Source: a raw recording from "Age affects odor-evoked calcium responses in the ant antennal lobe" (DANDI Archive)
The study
The authors image the antennal lobe of living clonal raider ants (Ooceraea biroi) during odour stimulation, to ask whether odour coding differs between nurse-like ants about two weeks old and forager-like ants about two months old. Five general odorants, two alarm pheromones or paraffin oil solvent are given; odours are at 3% or 48%.

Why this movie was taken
It is one of many recordings in that comparison, not chosen for what it shows. A 15-day-old worker (line B; ie1-DsRed, ObirOrco-QF2, 15xQUAS-GCaMP6s) receives 3% 3-hexanone, a general odorant, triggered from 2.4 to 7.4 s. GCaMP6s reports calcium in Orco-positive olfactory sensory axons in the glomeruli. Right antennal lobe; lateral up, anterior right (the picture may be rotated or mirrored). Top row: mean of 4 planes, 25-70 µm deep; bottom: 4 planes, 85-130 µm. Left: fluorescence; right: dF/F against the first 3 volumes (dark grey no change, brighter a rise, black a fall). Two-photon, 40 volumes 1.21 s apart, 0-47.18 s; 0.385 µm per pixel. Only 8 of 33 planes are used, so some glomeruli are missed. Planes are aligned in x and y only: depth shifts can cause flicker or lobe-wide mottling, and bleaching slow dimming.

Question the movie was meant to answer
Does calcium in the glomeruli change around the odour pulse, and if so where, when and for how long, as distinct from movement?

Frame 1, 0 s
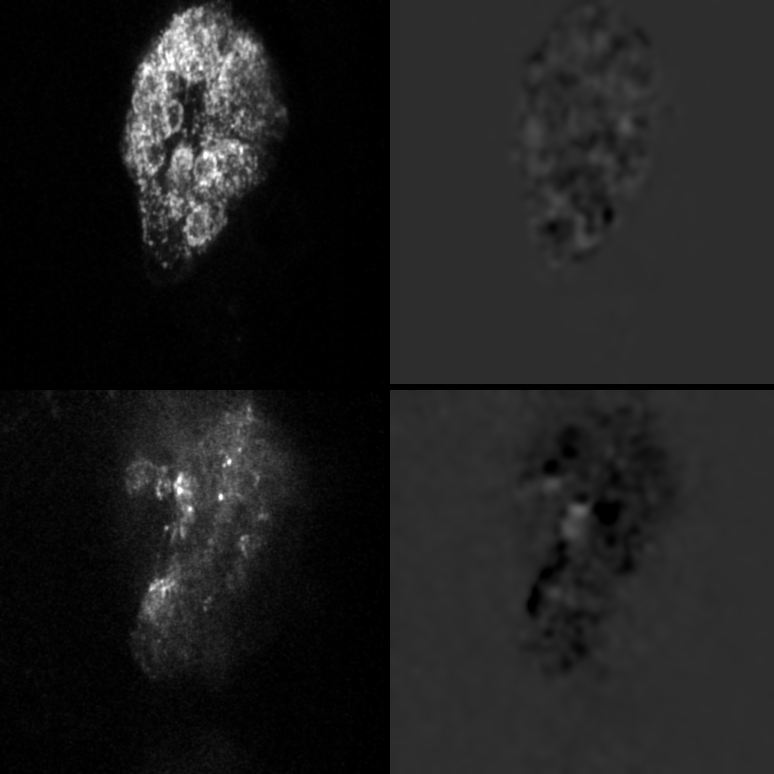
The right antennal lobe of this young worker is the first relay for smell, where olfactory sensory axons from the antenna end in glomeruli, each generally collecting axons that share a receptor. The axons shown here carry Orco, the co-receptor that works with tuned odorant receptors. When an odorant opens these channels, the neurons fire, calcium enters their terminals and transmitter passes to projection neurons and local interneurons, which are unlabelled. GCaMP6s should brighten with that calcium, so the 3-hexanone pulse at 2.4 s asks which receptor classes detect this ketone.

No odour has been given yet, and the terminals are at rest. In the shallower planes, resting GCaMP6s outlines packed glomeruli, several with brighter rims, probably because sensory axons end mainly in the outer shell. The dark gap between them lacks Orco axons and probably holds neurites of other neurons or a tract. The deeper lobe is dimmer, with a few bright rings and puncta, partly because tissue scatters light.

The shallow lobe shows only weak dF/F mottling. Deeper, neighbouring patches of apparent rise and fall sit beside bright structures, and much of the lobe reads slightly low. With this volume inside its own baseline, that pattern fits slight tissue movement better than calcium signalling, although spontaneous firing cannot be excluded.

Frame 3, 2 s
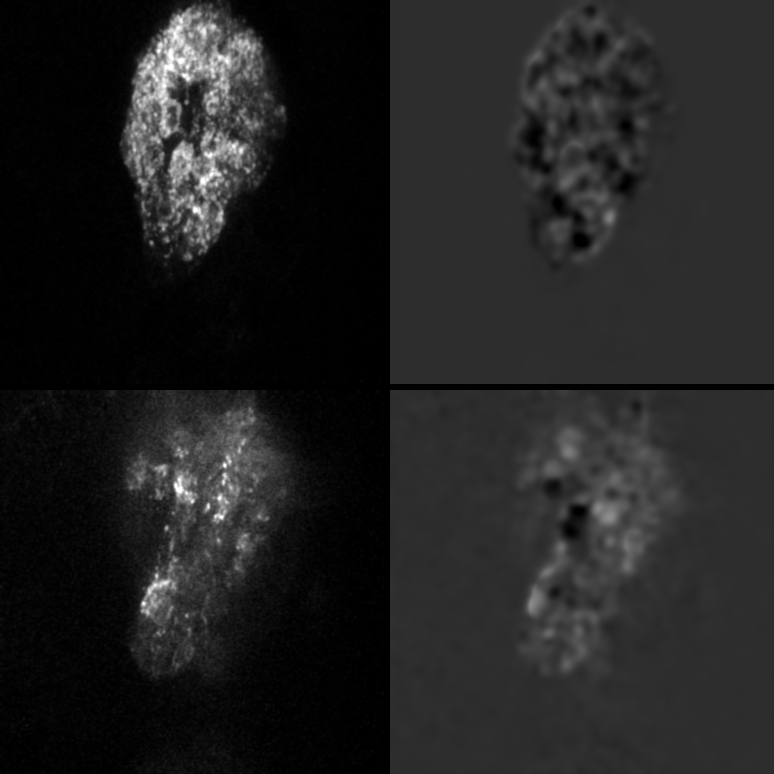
The antennal lobe has probably shifted in depth just as the odour valve is triggered, and no receptor class can yet be said to have answered 3-hexanone. The resting GCaMP6s picture barely changes in the second volume. In this third one, the rimmed glomeruli at the medial end of the shallow lobe lose their clear outlines, while deeper a glomerulus near the medial end gains a sharper rim and rows of axonal puncta appear. Calcium entry should brighten glomeruli in place, so different anatomy points to other tissue entering these planes. Muscle contraction or haemolymph pumping around the brain could push it this way.

The deeper dF/F largely mirrors 0 s, with former lows now high and the reverse. These three volumes define the baseline, so their deviations must roughly cancel, making that reversal partly arithmetic. The odour has also had little time to reach the antenna, though a very early, weak response could hide here.

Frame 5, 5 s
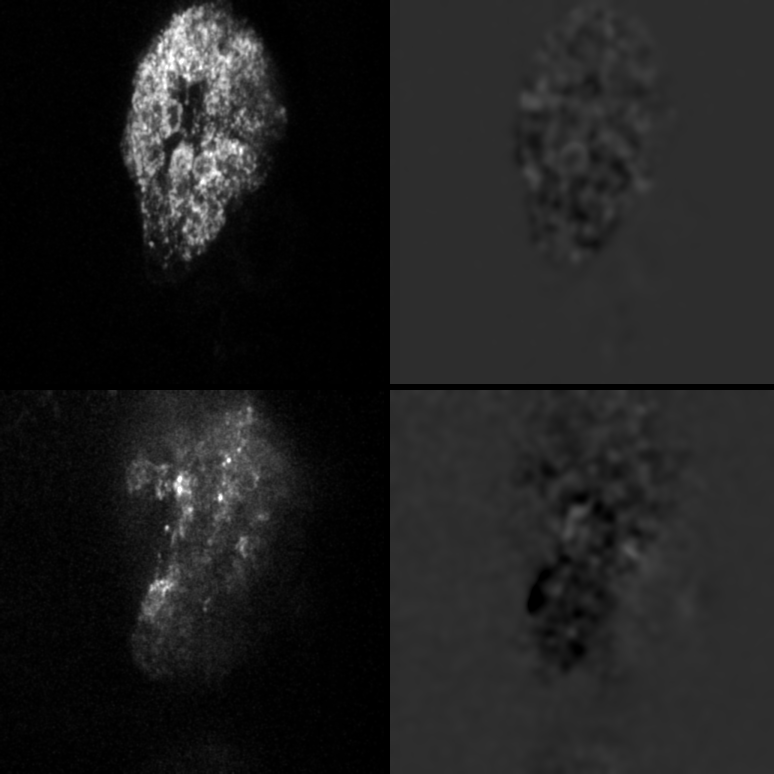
The sensory terminals show no clear calcium response to 3-hexanone about 2.4 s after the valve trigger, and most of the change looks like the lobe sliding back in depth. At 4 s the lobe was still largely displaced, with two deeper patches, one lateral and one central, reading high as they had at 2 s. Both have now faded, just as the shallow medial glomeruli regain the rims they had lost. Calcium held up by continuing odour should not vanish in step with returning anatomy, so those patches were probably tissue moving through the planes.

The deep medial end fell first, at 4 s, and its glomerulus then lost part of its bright rim, leaving a crescent of low dF/F. The return was therefore not uniform. Odour-evoked inhibition could also lower terminal calcium, but the changed outline favours movement. A weak response confined to a few glomeruli could still be hidden.

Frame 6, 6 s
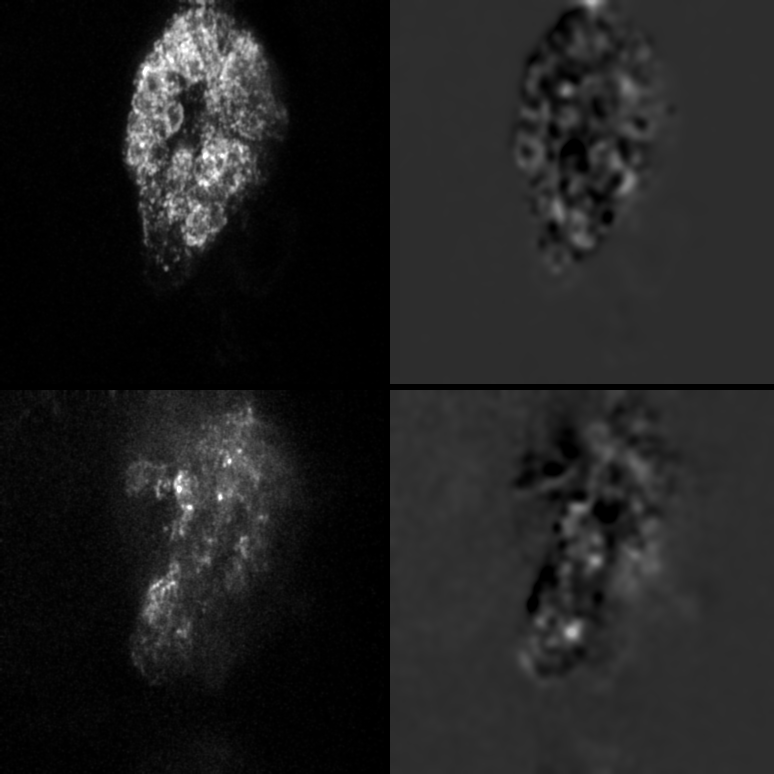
The antennal lobe jumps between 5 and 6 s, about 3.6 s after the trigger with the valve still open, and lands on the other side of its resting position from the shift at 2-4 s. In the shallow lobe, the gap without Orco axons changes shape, streaks resembling axon bundles appear near the lateral end, and the rounded medial glomerulus stands out again as it did at 0 s. Small rises and falls alternate throughout both depths, as expected when bright rims and darker cores are displaced, and averaged over each depth the GCaMP6s signal hardly changes. Calcium entering selected receptor classes should instead fill particular glomeruli.

Deeper, two compact foci, one medial and one central, each rise by about 40-45%, with a broader, fainter rise on the anterior side. The medial one coincides with newly visible puncta, so axons carried into the planes are one explanation; calcium entering the first receptor classes to detect the ketone is the other. One volume taken just after a jump cannot separate them: a response should persist and grow once the tissue is still. The ant may be moving in reaction to the odour, but this recording cannot show that.

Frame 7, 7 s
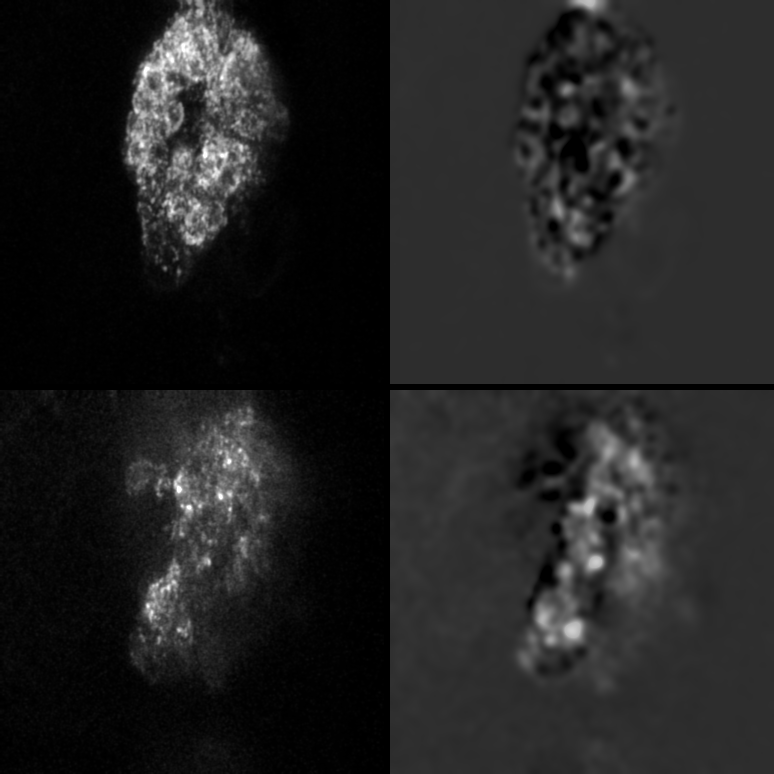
The deeper sensory terminals gain GCaMP6s signal over much of the lobe, about 4.9 s after the trigger and just before the valve closes, so a calcium response to 3-hexanone is more plausible here than at 6 s, though still unproven. The compact medial and central foci seen at 6 s roughly double, to about 85-90% above baseline, and a medial glomerulus and a broad lateral band now read high, the lateral band by about a quarter. The paired lows do not grow to match; several shrink, leaving a net gain that sideways displacement alone would not easily give.

Movement is now a weaker rival. The shallow lobe keeps its mottling but stays close to the position it took at 6 s, so no new jump accompanies this gain. The lows along the posterior edge persist, showing that the earlier displacement remains, and a slow depth shift confined to the deep tissue could still bring brighter axons into the planes. A rise over so many neighbouring regions fits such a shift, but it also fits several receptor classes detecting the ketone. Decay after odour ends, with outlines unchanged, would favour calcium.

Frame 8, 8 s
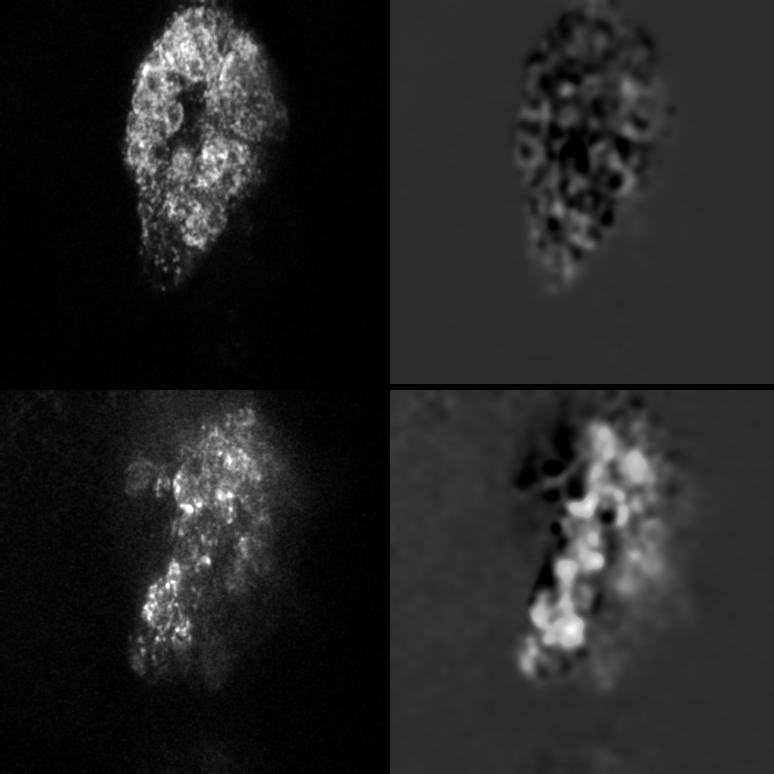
The deeper sensory terminals now most likely carry a real calcium rise, about 6 s after the trigger and 1 s after the valve closed. The medial and central foci seen at 7 s brighten in place and merge into a chain, and a rounded patch near the lateral end fills in. GCaMP6s brightens along the same structures, while the posterior lows hardly change and the shallow outlines stay almost as they were. A new displacement should have rearranged both depths, so calcium gains ground over movement.

Channel opening by 3-hexanone would explain this, with several neighbouring glomeruli involved but the shallow planes showing no matching rise. Continued growth after closure is compatible with odour lingering in the line and at the antenna, and with the slow kinetics of GCaMP6s. The unchanged lows and an arc around one dark central spot are probably leftover displacement, so the size of the rise remains uncertain, and a depth shift confined to deep tissue is not excluded.

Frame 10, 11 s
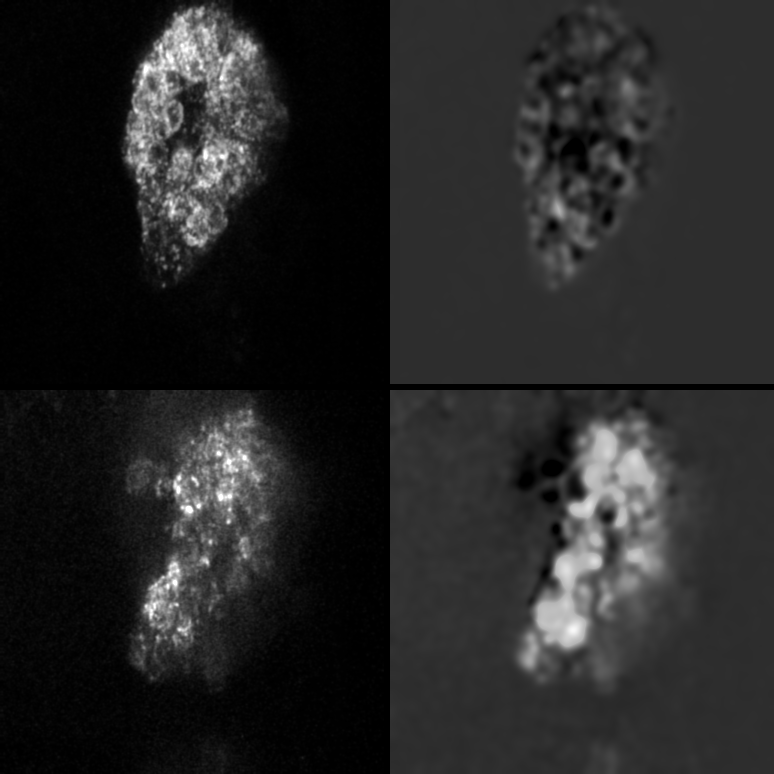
The deeper sensory terminals keep gaining calcium signal, now about 8.5 s after the trigger and 3.5 s after the valve closed. In the medial cluster, patches that formed an open chain fill into a rounded, glomerulus-sized area beside the earlier bright focus, which itself barely changes. The central patch broadens, and the glomeruli at the lateral end enlarge and nearly join, their mean rise growing from about 48% at 8 s to 70%. The growth continues from volume to volume.

Meanwhile the shallow lobe stays near the displaced position it took at 6 s, easing only slightly: the lows along the posterior edge shrink, the shallow mottling weakens a little at 11 s, and the rounded shallow medial glomerulus regains its rim. The small posterior glomeruli stay low. A deep rise that grows by nearly half while the shallow anatomy holds almost still favours odour-driven calcium entry, although a slow depth drift could still add to it. The anterior haze does not fade with the lows; it strengthens slightly and gains a brighter patch, so it may share in the response.

GCaMP6s kinetics alone would not readily explain so long a rise; late arrival or lingering of 3-hexanone at the antenna, with sustained firing, probably contributes.

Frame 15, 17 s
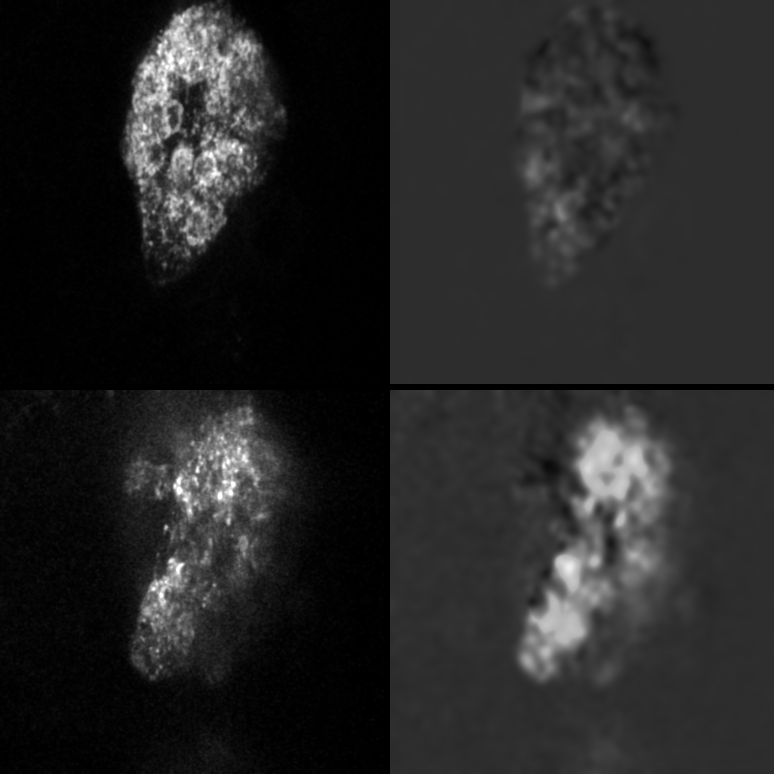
The deeper sensory terminals still hold raised GCaMP6s signal about 9.5 s after the valve closed, while the lobe passes back through its resting position. The shallow mottling fades mainly between 12 and 15 s, the deep posterior lows shrink alongside it, and the shallow outlines match 0-1 s best at about 15 s. At that match the lateral terminals read about 75% above baseline and the central focus well over 100%. A whole-lobe shift should have taken the deep rise with it, so its survival makes calcium the likeliest cause; only a depth offset confined to deep tissue would escape this test. The same match reveals a weaker shallow rise, about 10-13%, along the posterior-medial margin, so some shallow axons probably respond too.

The regions now diverge. The lateral patches fuse into one broad high area and hold, and the central focus stays strong as its side arm weakens. The medial cluster declines from about 93 to 65%, its brightest focus fading most, and the anterior haze thins. Receptor classes may be ending their responses at different times, but the medial decline accompanies the lobe's return, so it may include displacement. GCaMP6s decay alone is usually faster than this plateau, suggesting lingering 3-hexanone or prolonged firing.

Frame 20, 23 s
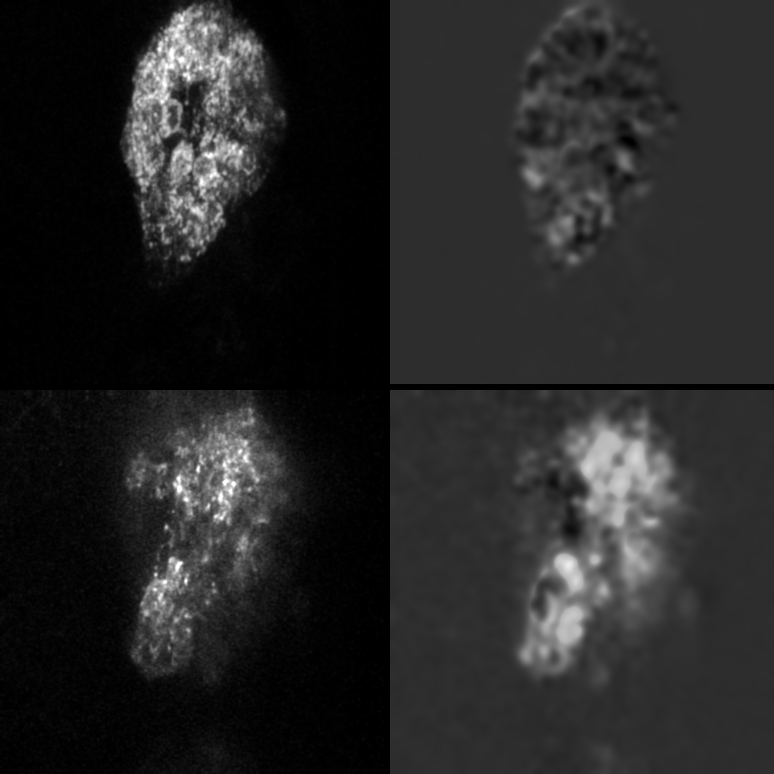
The deep lateral terminals and the central focus still hold raised GCaMP6s signal nearly 16 s after the valve closed, even though the lobe has begun to move again. The shallow lobe mottles faintly at 18 s, then strongly from 22 s as its medial outlines change, so the calm at 17 s was only temporary. It is moving toward the position it held at 2-4 s. Through this the lateral area stays near 72% and the central focus near 110% above baseline, whereas at 2-4 s, in a similar position, both read only about 13% or less. Depth offset can therefore account for only a small part of these rises, which favours sustained calcium.

The medial cluster is less trustworthy. It dims at 18 s, recovers, then breaks up at 22 s and by 23 s surrounds a dark hollow, as the shallow mottling rises. Movement probably causes much of this, so the breakup should not be read as its response ending.

With no clear decay since 17 s, lingering 3-hexanone or prolonged firing remains likely. The shallow lobe averages about 5% above baseline, most clearly along its posterior-medial margin, so bleaching is not yet visible there.

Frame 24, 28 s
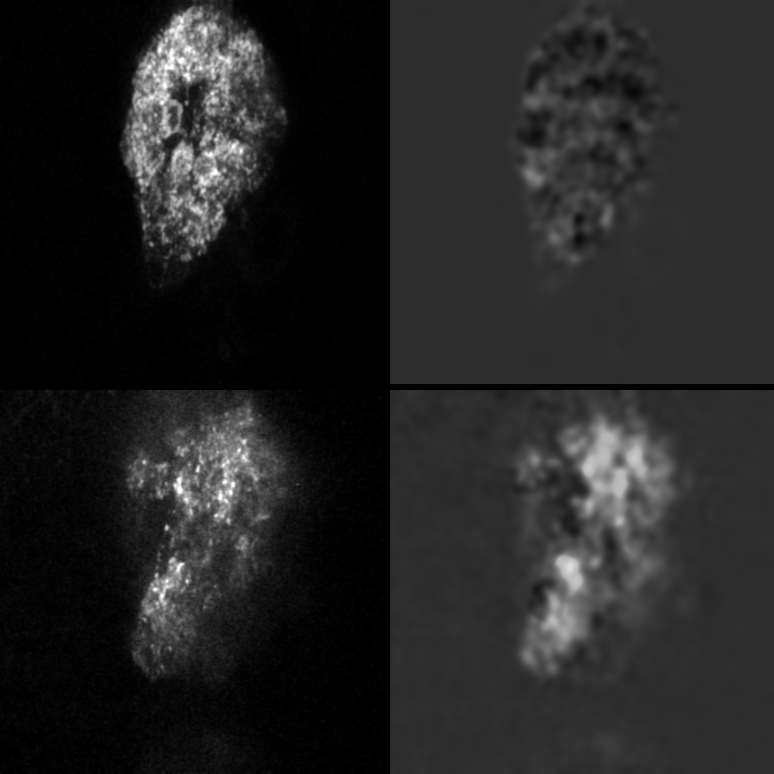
The deep sensory terminals still hold raised GCaMP6s signal about 20 s after the valve closed, but over a smaller area now that the displacement seen at 23 s has eased a little. Most of the change came in one volume, at 24 s. The medial hollow gave way to a continuous high area with a low along its posterior edge, the bright block beside the hollow vanished, and the anterior haze thinned as shallow mottling weakened. That bears out movement as the cause of the medial breakup.

The lateral area also narrowed and opened gaps at 24 s, falling from about 72 to 61%, so part of its 23 s extent was probably displacement. Its core then eased to about 55% and the central focus held near 90% to 28 s, while the medial area and anterior haze faded slightly. The shallow anatomy still resembles 2-4 s, when these two sites read about 13% or less, so a fixed depth offset explains only a minor share and lingering ketone or prolonged firing the rest. The weak rise along the shallow posterior-medial margin persists in this position too. A small posterior glomerulus turned from low to weakly high by 27 s, too late and too slight to call an odour response; residual drift is likelier.

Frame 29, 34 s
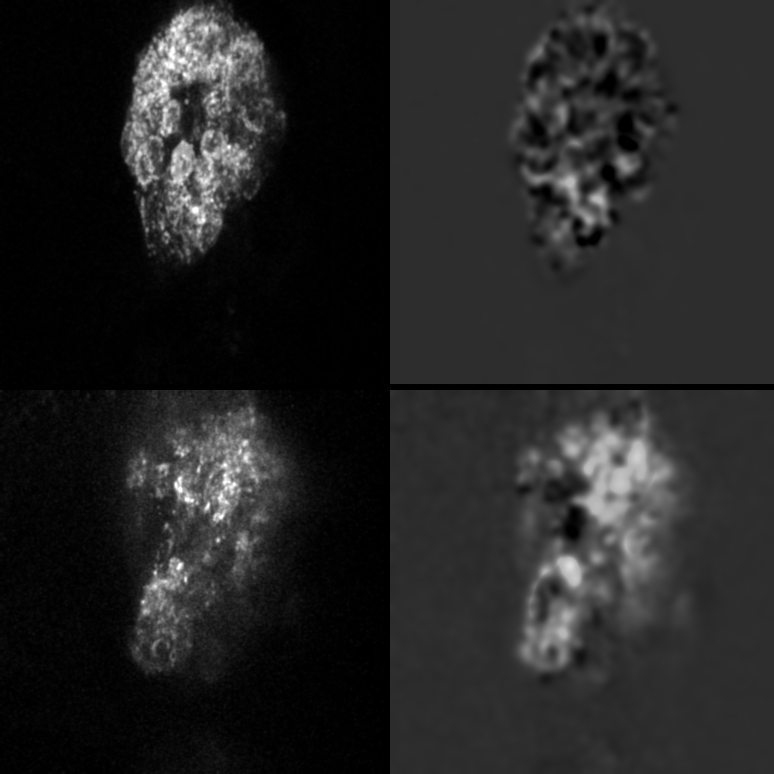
The antennal lobe moves abruptly again between 31 and 33 s, yet the deep central focus and lateral core still hold raised GCaMP6s signal about 26 s after the valve closed. The shallow lobe stays fairly quiet until 31 s, then mottles strongly as its glomerular outlines change. The deep medial area opens at the same moment into a bright rim around a dark hollow, resembling 23 s, and by 34 s a ring-shaped glomerulus is visible at its tip. The shallow outlines differ more from rest than at any earlier time, so the lobe has gone beyond its 23 s position, perhaps pushed by recurring muscle contractions.

Because the central focus stays near 90% across the jump, sustained calcium remains its best explanation. Decay is nevertheless under way: the lateral core had slipped from about 72% at 23 s to 52% by 30-31 s, before the jump, which is slow for a five-second pulse. Its partial recovery to 60%, its firmer medial edge and the renewed anterior haze come with the jump and probably include displacement. The low between the lateral and central regions deepens from 29 s; a low in the same place appeared at 2-4 s, before any clear response, so drift explains it better than reduced firing.

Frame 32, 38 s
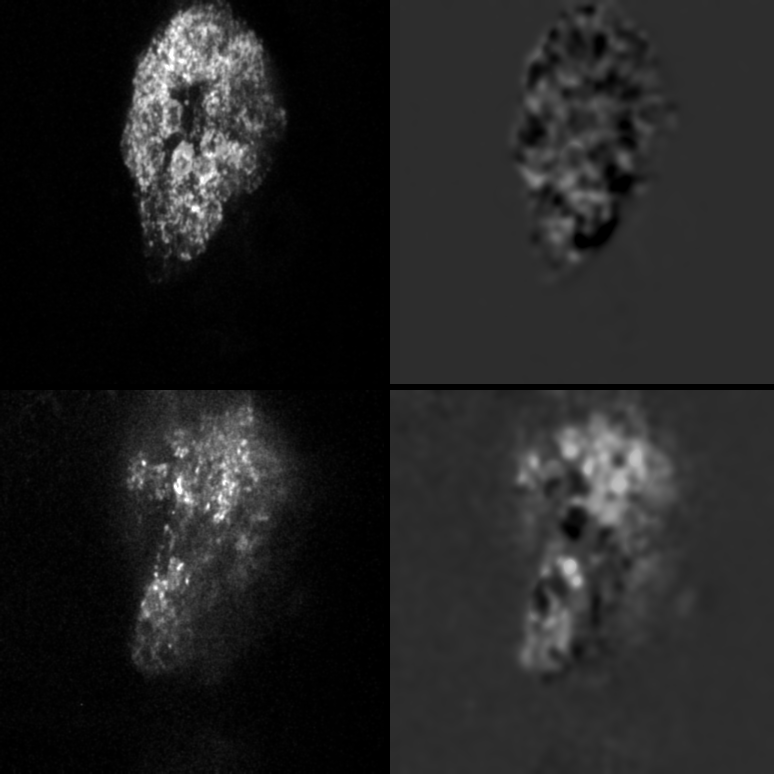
The antennal lobe slips out of its extreme position, mostly between 34 and 35 s, and the deep lateral core still holds raised GCaMP6s signal about 30 s after the valve closed. The shallow mottling weakens at 35 s, and the bright rim around the deep medial hollow breaks up. The ring-shaped glomerulus at the tip is lost by 36 s, and the anterior haze fades over the same volumes. Those features were therefore largely displacement.

The return is not to rest but close to the position held at 2-4 s: the shallow outlines match that time well, while a strong low spreads along the shallow medial edge and deep lows appear beside the medial area.

The central focus shrinks from one block into two small spots, falling from about 90 to 55%, and the medial cluster dims with it. Much of this loss comes between 35 and 38 s, after the jump, when the shallow lobe is nearly still, so calcium declining in those axons is plausible, although a slight deep shift could also remove part of the focus. The lateral core keeps its pattern but drops to about 47%. In a similar position at 2-4 s it read only 10-13%, so a depth offset can supply only the smaller part and prolonged firing probably supplies the rest.

